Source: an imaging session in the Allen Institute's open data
# A thirteen-minute run uncovers a slow seesaw among the inhibitory cells of visual cortex

Twenty-seven minutes into a training session, a mouse that had been sitting and working for water began to run. It covered about 410 metres in thirteen minutes, with one stop of 47 s, and earned no rewards. Then it sat down and, after a pause, went back to work. The same striped patterns stayed on the screen throughout, and the same 482 inhibitory neurons in its primary visual cortex stayed under the microscope.

The run exposed a division of labour that was much harder to see at rest. In the sitting mouse the inhibitory cells rose and fell largely together, and a change of pattern briefly excited most of them. In the running mouse, each change pushed two fifths of the cells down for many seconds while a smaller group surged. As the picture grew stale, the balance slowly tipped back. All the while, the cells kept a precise record of which motionless pattern was on the screen.

## The circuit and the experiment

Cortical inhibition comes from several families of cells. Parvalbumin (PV) cells inhibit the cell bodies of excitatory neurons, and somatostatin (SST) cells inhibit their dendrites. VIP cells mainly inhibit SST cells, which inhibit them in return. Neurogliaform cells, common near the surface, spread a slower inhibition. In this adult female mouse all these families were targeted with the calcium indicator jGCaMP8s. They cannot be told apart here, so every assignment of a cell to a family is a guess.

The cells lay in eight planes, each 400 µm across, from 36 to 306 µm deep, spanning roughly layers 1 to 3. Each plane was imaged about 11 times a second, and cells seen in two planes were counted once. Activity is given as ΔF/F, the percentage by which a cell's fluorescence exceeds its baseline. Differences are in percentage points. A cell is said to respond or discriminate when it does so across trials at p < 0.01.

The mouse was head-fixed on a running disc. The task was the first stage of change-detection training in which it must earn its water (Groblewski et al., 2020). A static grating filled the screen and switched between vertical and horizontal with no blank in between. A lick within a second of the switch was rewarded. There were 260 changes, typically 10 s apart, with a range of 7 to 68 s. Twelve came with a free drop of water and were not scored, five at the start and seven during the run.

The mouse had partly learned the rule. Before the run it reported 71 of 87 changes, but it also licked at 5 of 16 sham changes, when nothing happened on the screen. Over the hour it cut short 60% of trials by licking too early. It reported none of 70 changes during the running period, although it licked after the first three free drops, and 42 of 91 afterwards.

## Running lifts inhibition to a plateau that does not follow speed

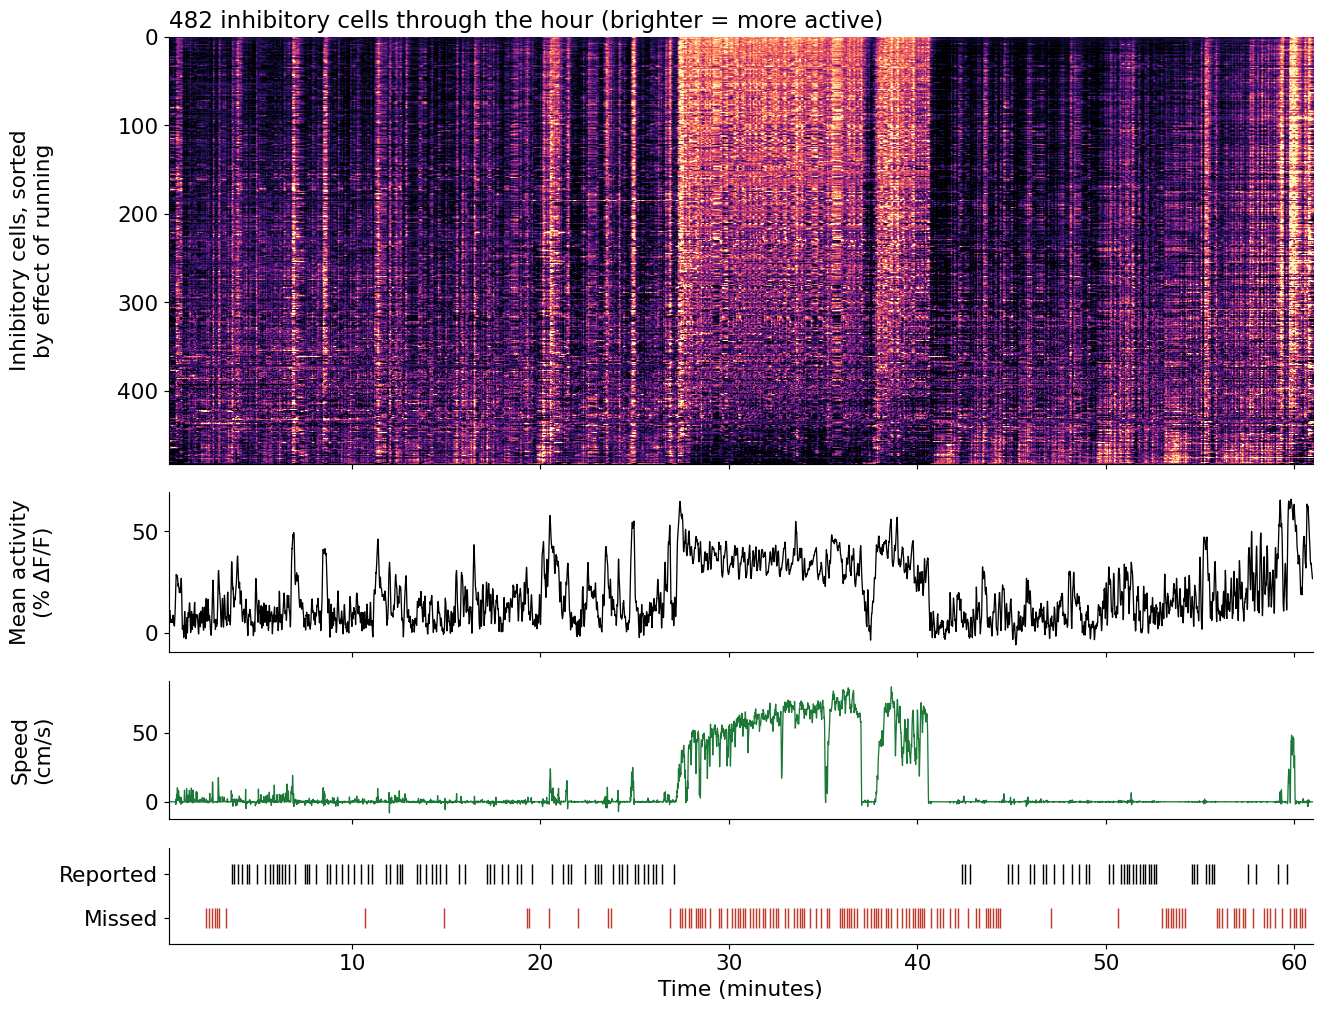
Mean activity was 10% at rest before the run, 38% while running and 14% at rest afterwards. Running raised 82% of cells above both of their resting levels and lowered only 9% below both. The cells nearest the surface gained least, 10 points against 28 for those beneath. Activity fell back as soon as the mouse stopped, which argues against drift, although the resting level crept up to 21% in the last ten minutes. The rise with running also survived full subtraction of the glow from the neuropil, the mesh of axons and dendrites around each cell.

Activity became dense as well as high. At a typical moment of rest, about a third of the cells stood clearly above their own quiet level. During running, 60% did.

The cells signalled that the mouse was running, but hardly how fast. They were most active, at 54%, in the first 25 s, when the mouse managed only 29 cm/s. Later it accelerated from 45 to 68 cm/s while their activity slipped from 38% to 35%. After the initial overshoot, the plateau held for as long as the mouse ran.

Running is known to activate VIP, SST and PV cells alike when a visual stimulus is present (Pakan et al., 2016). Here the plateau was indifferent to speed, and brief surges reached the same height in the sitting mouse. Both suggest an arousal signal, perhaps acetylcholine.

## The first response to a change is nearly the same whatever the mouse does

At rest, a change excited 84% of cells (64% after full neuropil subtraction) and suppressed 2%. The population began to respond within about 50 ms and peaked at around half a second. The response grew with depth, from 6 points in the top two planes to 16 in the bottom two, which lie closest to the main input from the thalamus.

Over the first quarter of a second, the mean rise was 6.9 points when the sitting mouse went on to report the change, 6.3 when it missed it, and 7.3 when it was running. These values were statistically indistinguishable, although a fifth of the individual cells differed between rest and running. The same cells responded strongly in all three conditions, with correlations of about 0.9 between the patterns. Nor did this early response wear out: it was 6.7 points in the first quarter of an hour or so and 7.1 in the last ten minutes.

The running mouse evidently still registered the changes. It slowed for about a second after 53 of 63 unrewarded changes, on average from 57 to 51 cm/s, and did not slow after sham changes. The early inhibitory volley is probably driven directly by the incoming visual signal. Whatever stopped the mouse from reporting the changes left it intact.

## During running, each change tips a seesaw

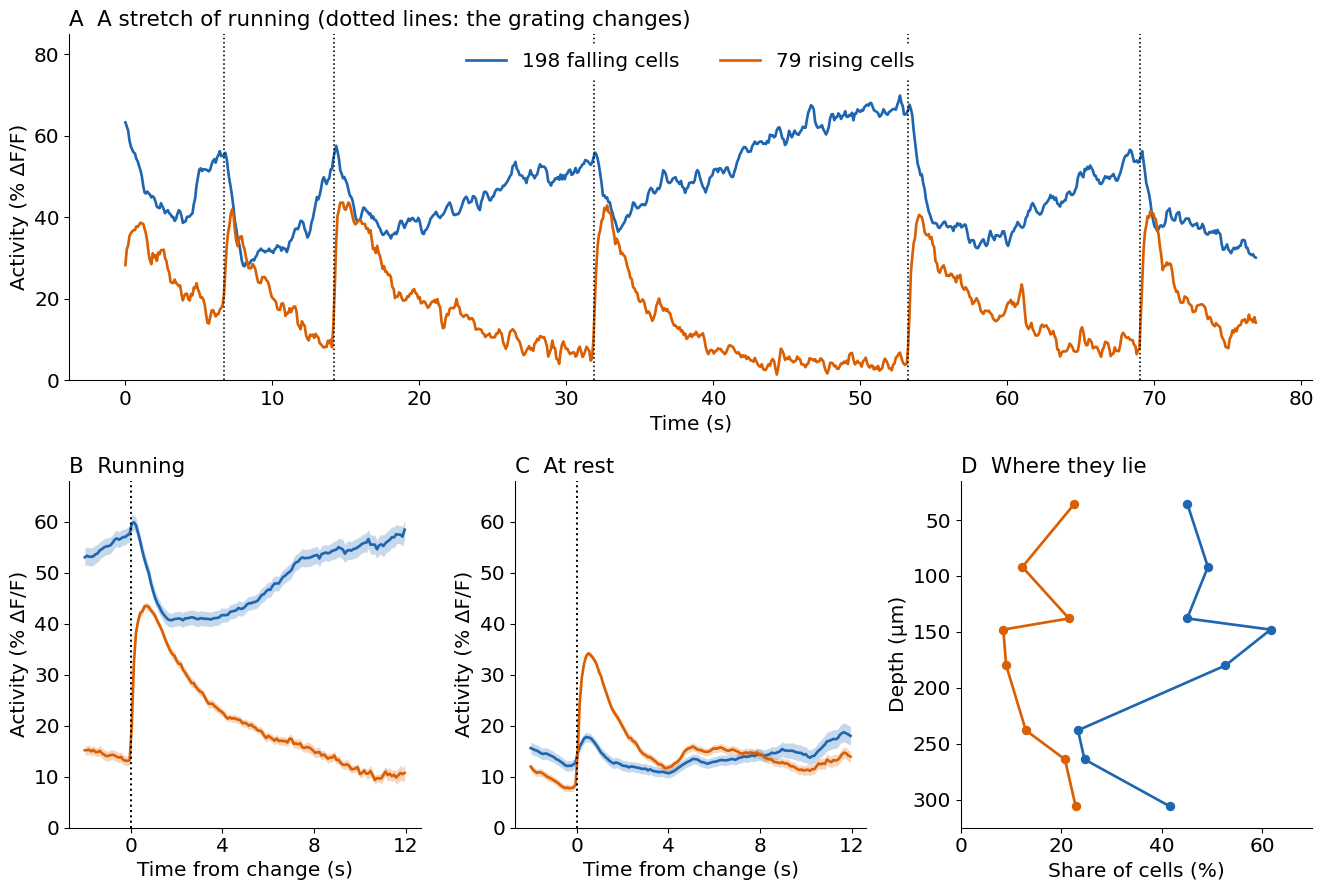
What followed the first volley depended strongly on state. During running, 198 cells (41%) were below their previous level 1.5 to 3.5 s after a change, and 79 cells (16%) were above it. Call them falling and rising cells. Panel A shows the two groups through five successive changes, and panels B and C show their averages.

Falling cells were the ones that running had recruited most, by 37 points against 9 for rising cells. A change took away about a third of that gain. They dropped from 56% to 41% within two seconds and stayed low for several more. They were halfway back at 6.6 s and regained their starting level at about 10 s, the usual wait between changes. Given longer, they kept climbing, to 63% under the few gratings that lasted beyond 15 s. Rising cells did the reverse, jumping from 14% to 44% in 0.6 s and then fading over ten seconds or more. Falling cells made up half of the population above 190 µm and 28% below it (panel D).

The division was stable. At least 99% of the falling cells identified in one half of the run also fell, on average, in the other half. Random moments of running produced such a fall in fewer than 1% of cells, and sham changes produced no fall in the group. All four gratings caused it, so it was not simply the loss of a preferred pattern. The mouse's brief slowing explains at most a part. After 23 changes it was running at least as fast as before by the time of the trough, and the drop was still 12 points, against 17 after the others.

Half of the seesaw was plain even at rest. Rising cells surged almost as much as during running, but faded within four seconds. Of the falling cells, 69% were briefly excited by a change, and their later dip averaged under one point. Calcium reveals little about inhibition of a cell that is already quiet, however. When 29 resting changes caught these cells active, they dropped by 12 points, twice as much as at comparable moments without a change. Running may therefore expose the seesaw largely by giving them a height from which to fall.

A small core of cells opposed the falling group even beyond this stereotyped sequence. Seventeen cells, 14 of them rising cells and 11 in the three deepest planes, were picked out in the first half of the run. In the second half, their fluctuations around the average response mirrored those of the falling group, with a correlation of −0.53. At rest the same two groups moved together, at +0.38. About seven cells showed the opposition in raw fluorescence, but for the core as a whole it emerged only once the shared neuropil glow was discounted. It did not extend to the full rising group.

Other work offers a likely circuit. VIP cells are driven by running but suppressed by high-contrast gratings, whereas SST cells have the complementary contrast preference (Millman et al., 2020). Over ten seconds of a drifting grating, SST responses mostly decline while VIP and PV responses grow (Heintz et al., 2022). A reasonable guess is that a fresh grating excites SST cells, which hold down VIP cells and other superficial interneurons until their own drive adapts. VIP cells in well-trained mice also ramp up when an expected image is withheld (Garrett et al., 2020), so the slow recovery could instead reflect anticipation. Adaptation is the simpler reading here, because this mouse was not performing the task at the time.

## The cells hold a motionless pattern, including where its stripes lie

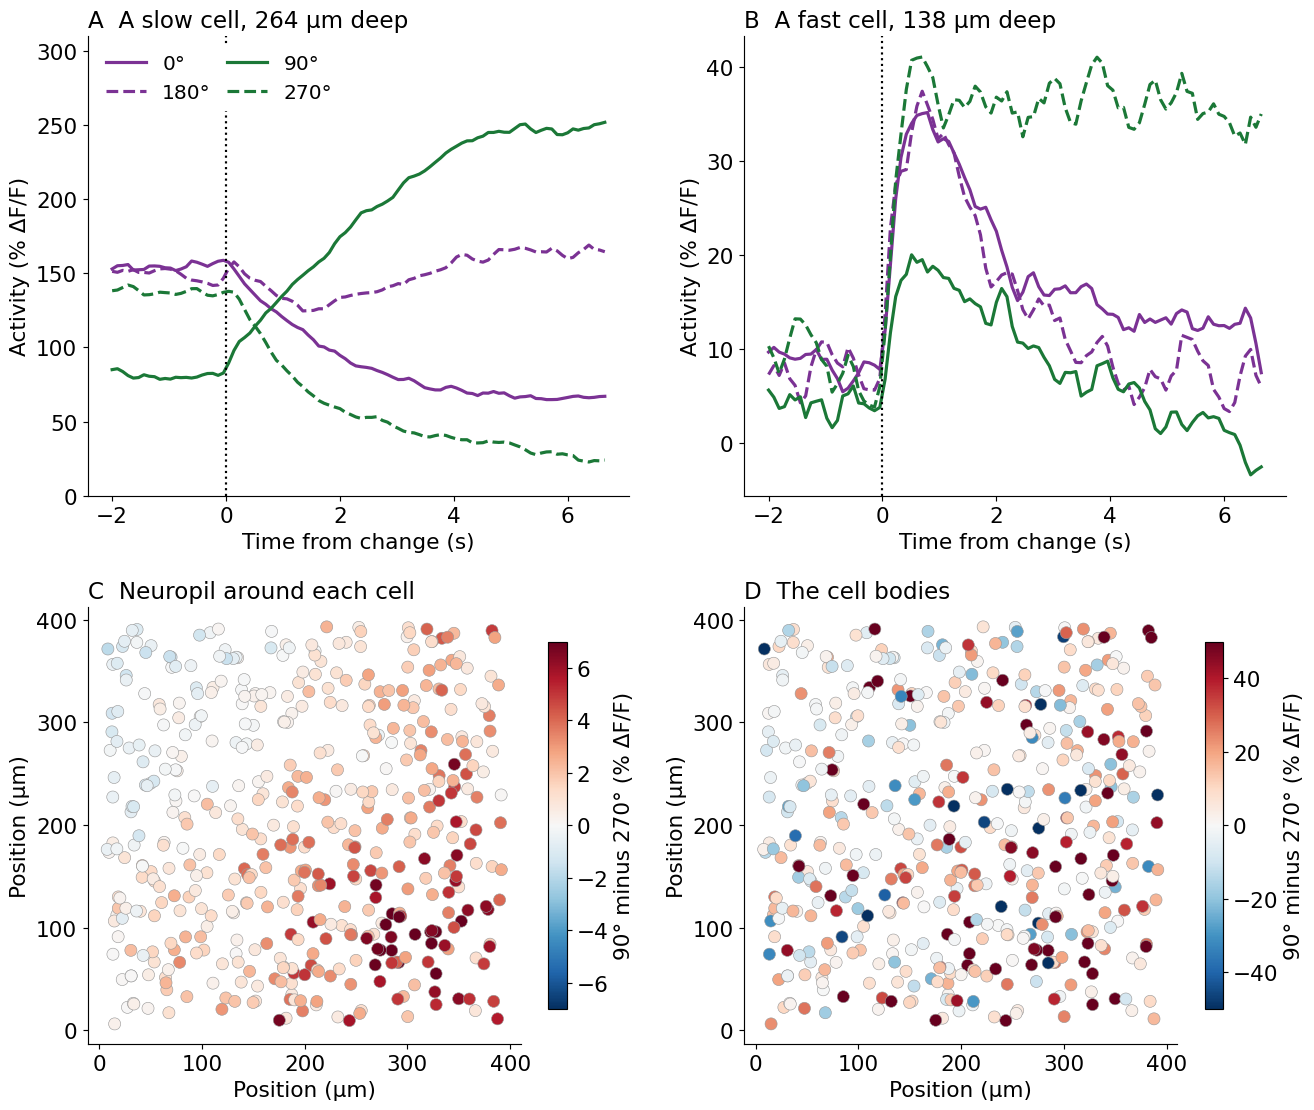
There were four gratings, named 0°, 90°, 180° and 270°. The 0° and 180° gratings share an orientation, as do 90° and 270°. By the design of the task, the members of each pair should differ only in phase, with black and white stripes exchanged.

Inhibitory cells are often described as pooling their neighbours' activity so broadly that such detail is lost. These cells kept it. During running, 70% of them distinguished among the four gratings 4 to 6.5 s after the change, against 1% with shuffled labels. Fully 58% distinguished the two phases of at least one orientation. Panels A and B show two strongly selective examples, whose best and worst gratings have the same orientation. Across cells, exchanging black and white altered activity by 25 points (root mean square), at least as much as the 21 points for turning the grating through a right angle. Selective cells were commoner below 190 µm (79%) than in the top two planes (50%).

Running enlarged these sustained differences threefold, from 8 points at rest. With equal numbers of trials, only 22% of cells were selective at rest. Even so, the population identified the grating on all 247 held-out trials of clear rest or running. Readouts trained only at rest were correct on nearly every running trial, so running amplified an existing code. That code also lasted. Among gratings that stayed up long enough, 32 of 33 could still be identified 20 s after they appeared. Running speed did not differ between gratings, and the selectivity survived full neuropil subtraction.

In fluorescence, selectivity seemed to build up, from 23% of cells in the first half-second to 70% later. Much of that growth is probably calcium accumulating. Firing inferred from the traces was most selective at the onset and then held steady at about half that strength.

Sustained input from neurons that prefer light or dark at one spot in the visual field could produce this signal. Small eye movements may keep refreshing it. Because the two phases never followed each other directly, the cells were distinguishing a detail the task never asked about.

## The neuropil carries a smooth map, and the cell bodies a mosaic

Phase preference varied smoothly across the inhibitory neuropil, which blends the processes of many cells (panel C above). During running, one corner of the field was about 7 points more active for the 90° grating, while the opposite corner slightly favoured 270°. A simple gradient explained 53% of the variation. It ran in a similar direction in all eight planes and reappeared more weakly at rest. Uneven brightness of the image did not account for it.

The cell bodies followed this map only loosely (panel D). Their preferences tilted the same way, by about 20 points across the field, but neighbours differed so much that the gradient explained just 5% of their variation. Among selective cells within 50 µm of each other across the cortical surface, 36% of pairs preferred opposite phases, little different from the 42% for pairs more than 200 µm apart.

The gradient is probably the imprint of a stripe on the cortical map of visual space, with each cell adding its own selection of light-driven and dark-driven inputs. One observation sits awkwardly with this. The other pair of gratings produced a weaker gradient, explaining 33% of the neuropil's variation, and it lay only about 40° away from the first, where the simplest map would predict a right angle. Receptive fields were not measured, so the explanation remains a guess.

## At rest, the cells share one large fluctuation

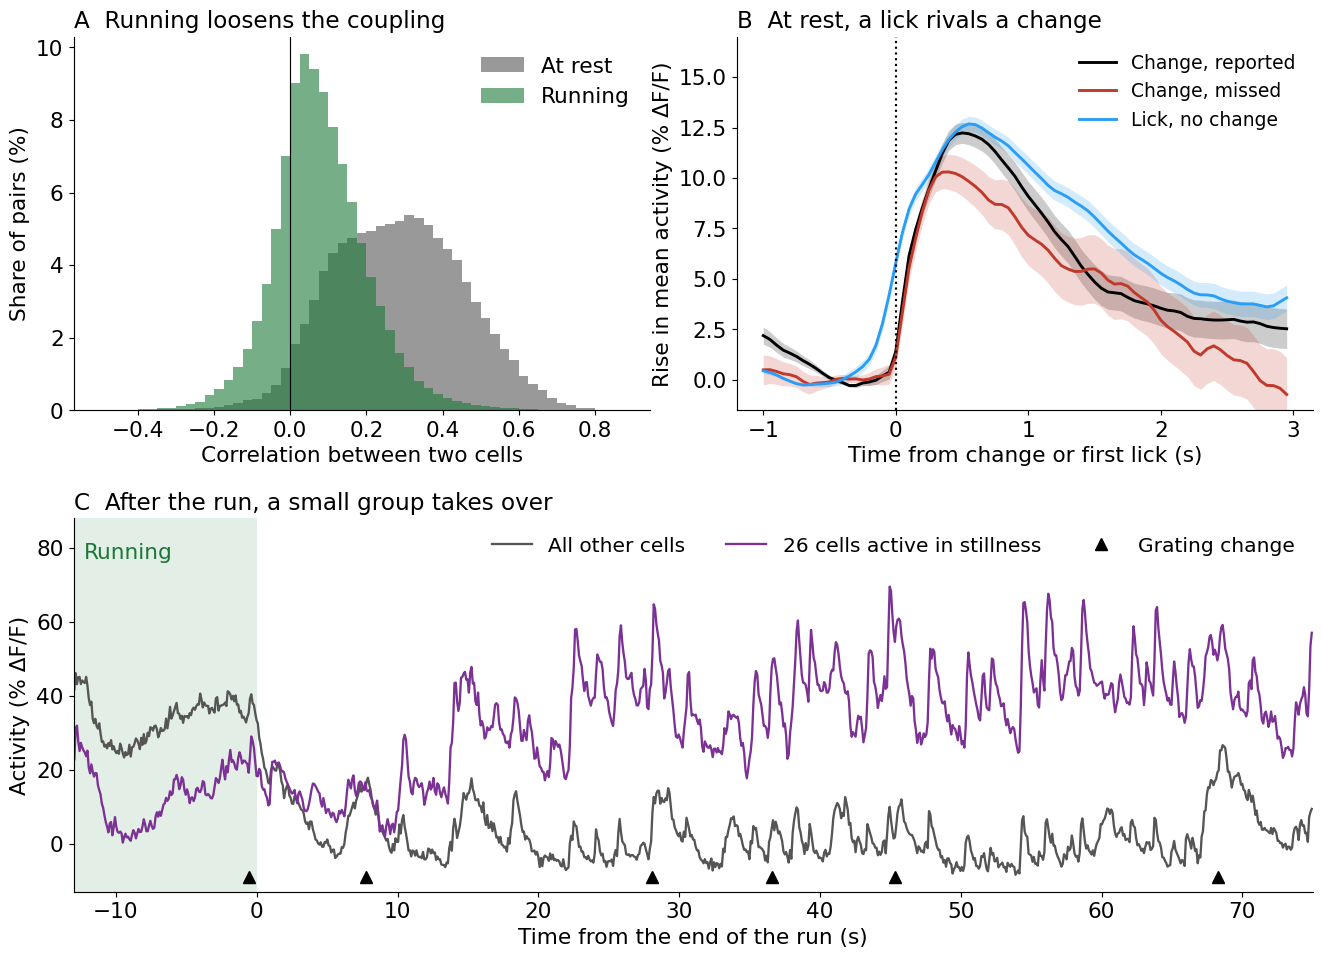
Beyond their average responses to the gratings, pairs of cells at rest were correlated at 0.28 on a timescale of half a second. During running this fell to 0.08 (panel A). The coupling was 0.27 before the run and 0.31 after it. A single pattern, in which 99% of cells moved in the same direction, carried 32% of the resting variability. The leading pattern during running carried 12%. Individual cells fluctuated almost as much as before, but more independently. Full neuropil subtraction lowered both correlations, to 0.19 and 0.05, and preserved the contrast.

Some of the shared surges accompanied the mouse's own actions. At 279 bouts of licking with no change on the screen, 97% of cells became more active (85% after full neuropil subtraction). They rose by 11 points on average, as much as for a real change, beginning about a tenth of a second before the tongue touched the spout (panel B). The two responses hardly added. A reported change, with its lick and reward, raised activity by 10 points, and a missed change by 9.

Licking was not the only source, because resting correlations were just as high well away from any lick. The likely cause is a stream of brief arousals and small movements, each sending a common pulse through the network. Running may hold that input steadily high and so remove its fluctuations. Brain motion or eye movements at the moment of licking could also contribute.

## A few superficial cells take over in stillness

About 20 s after the run ended, the disc beneath the mouse fell almost perfectly still for three quarters of a minute (panel C above). Most inhibitory cells sank to their baseline, but 26 became unusually active, averaging 41% against their usual resting 19%. Sixteen of them lay in the top two planes, which held only a quarter of all cells.

They were active in sharp, shared bursts, 17 in 46 s, typically 2.6 s apart. All but two or three came with no change on the screen. A further 38% of the other cells joined in more weakly. Such bursts occurred about 8 times a minute during ordinary rest, nearly half of them at a lick or a change, and only once or twice a minute during running.

Outside this episode, the group stood out mainly by staying active when the others fell quiet. In other motionless stretches it averaged 27%, against 24% around licking in the same few minutes, while the remaining cells sank from 24% to 11%. Its activity was also somewhat higher before missed changes. It predicted misses less well than the time since the last lick did, so it gives no evidence that these cells cause lapses.

Particular subtypes of PV, SST and neurogliaform cells are known to be most active in the synchronized cortical state of low arousal (Bugeon et al., 2022). The shallow position of this group makes neurogliaform cells a candidate, and the bursts may be waves of that drowsy state.

## What the hour suggests

Inhibition in this patch of cortex carried several signals on different timescales. A fast volley marked every change regardless of behaviour. A sustained, cell-specific pattern said which grating was present. Behavioural state set the overall level, and how plainly the opposing groups stood out from the fluctuation they all shared. If the guesses about cell identity are right, an aroused cortex inhibits dendrites most strongly just after the scene changes, and releases them over the next ten seconds or more.

This rests on one mouse and essentially one long run, in which locomotion, arousal and abandonment of the task came together. Neither the pupil nor the excitatory cells were measured here. The session shows how the inhibitory cells rearranged themselves, but not what that did to the neurons they inhibit.

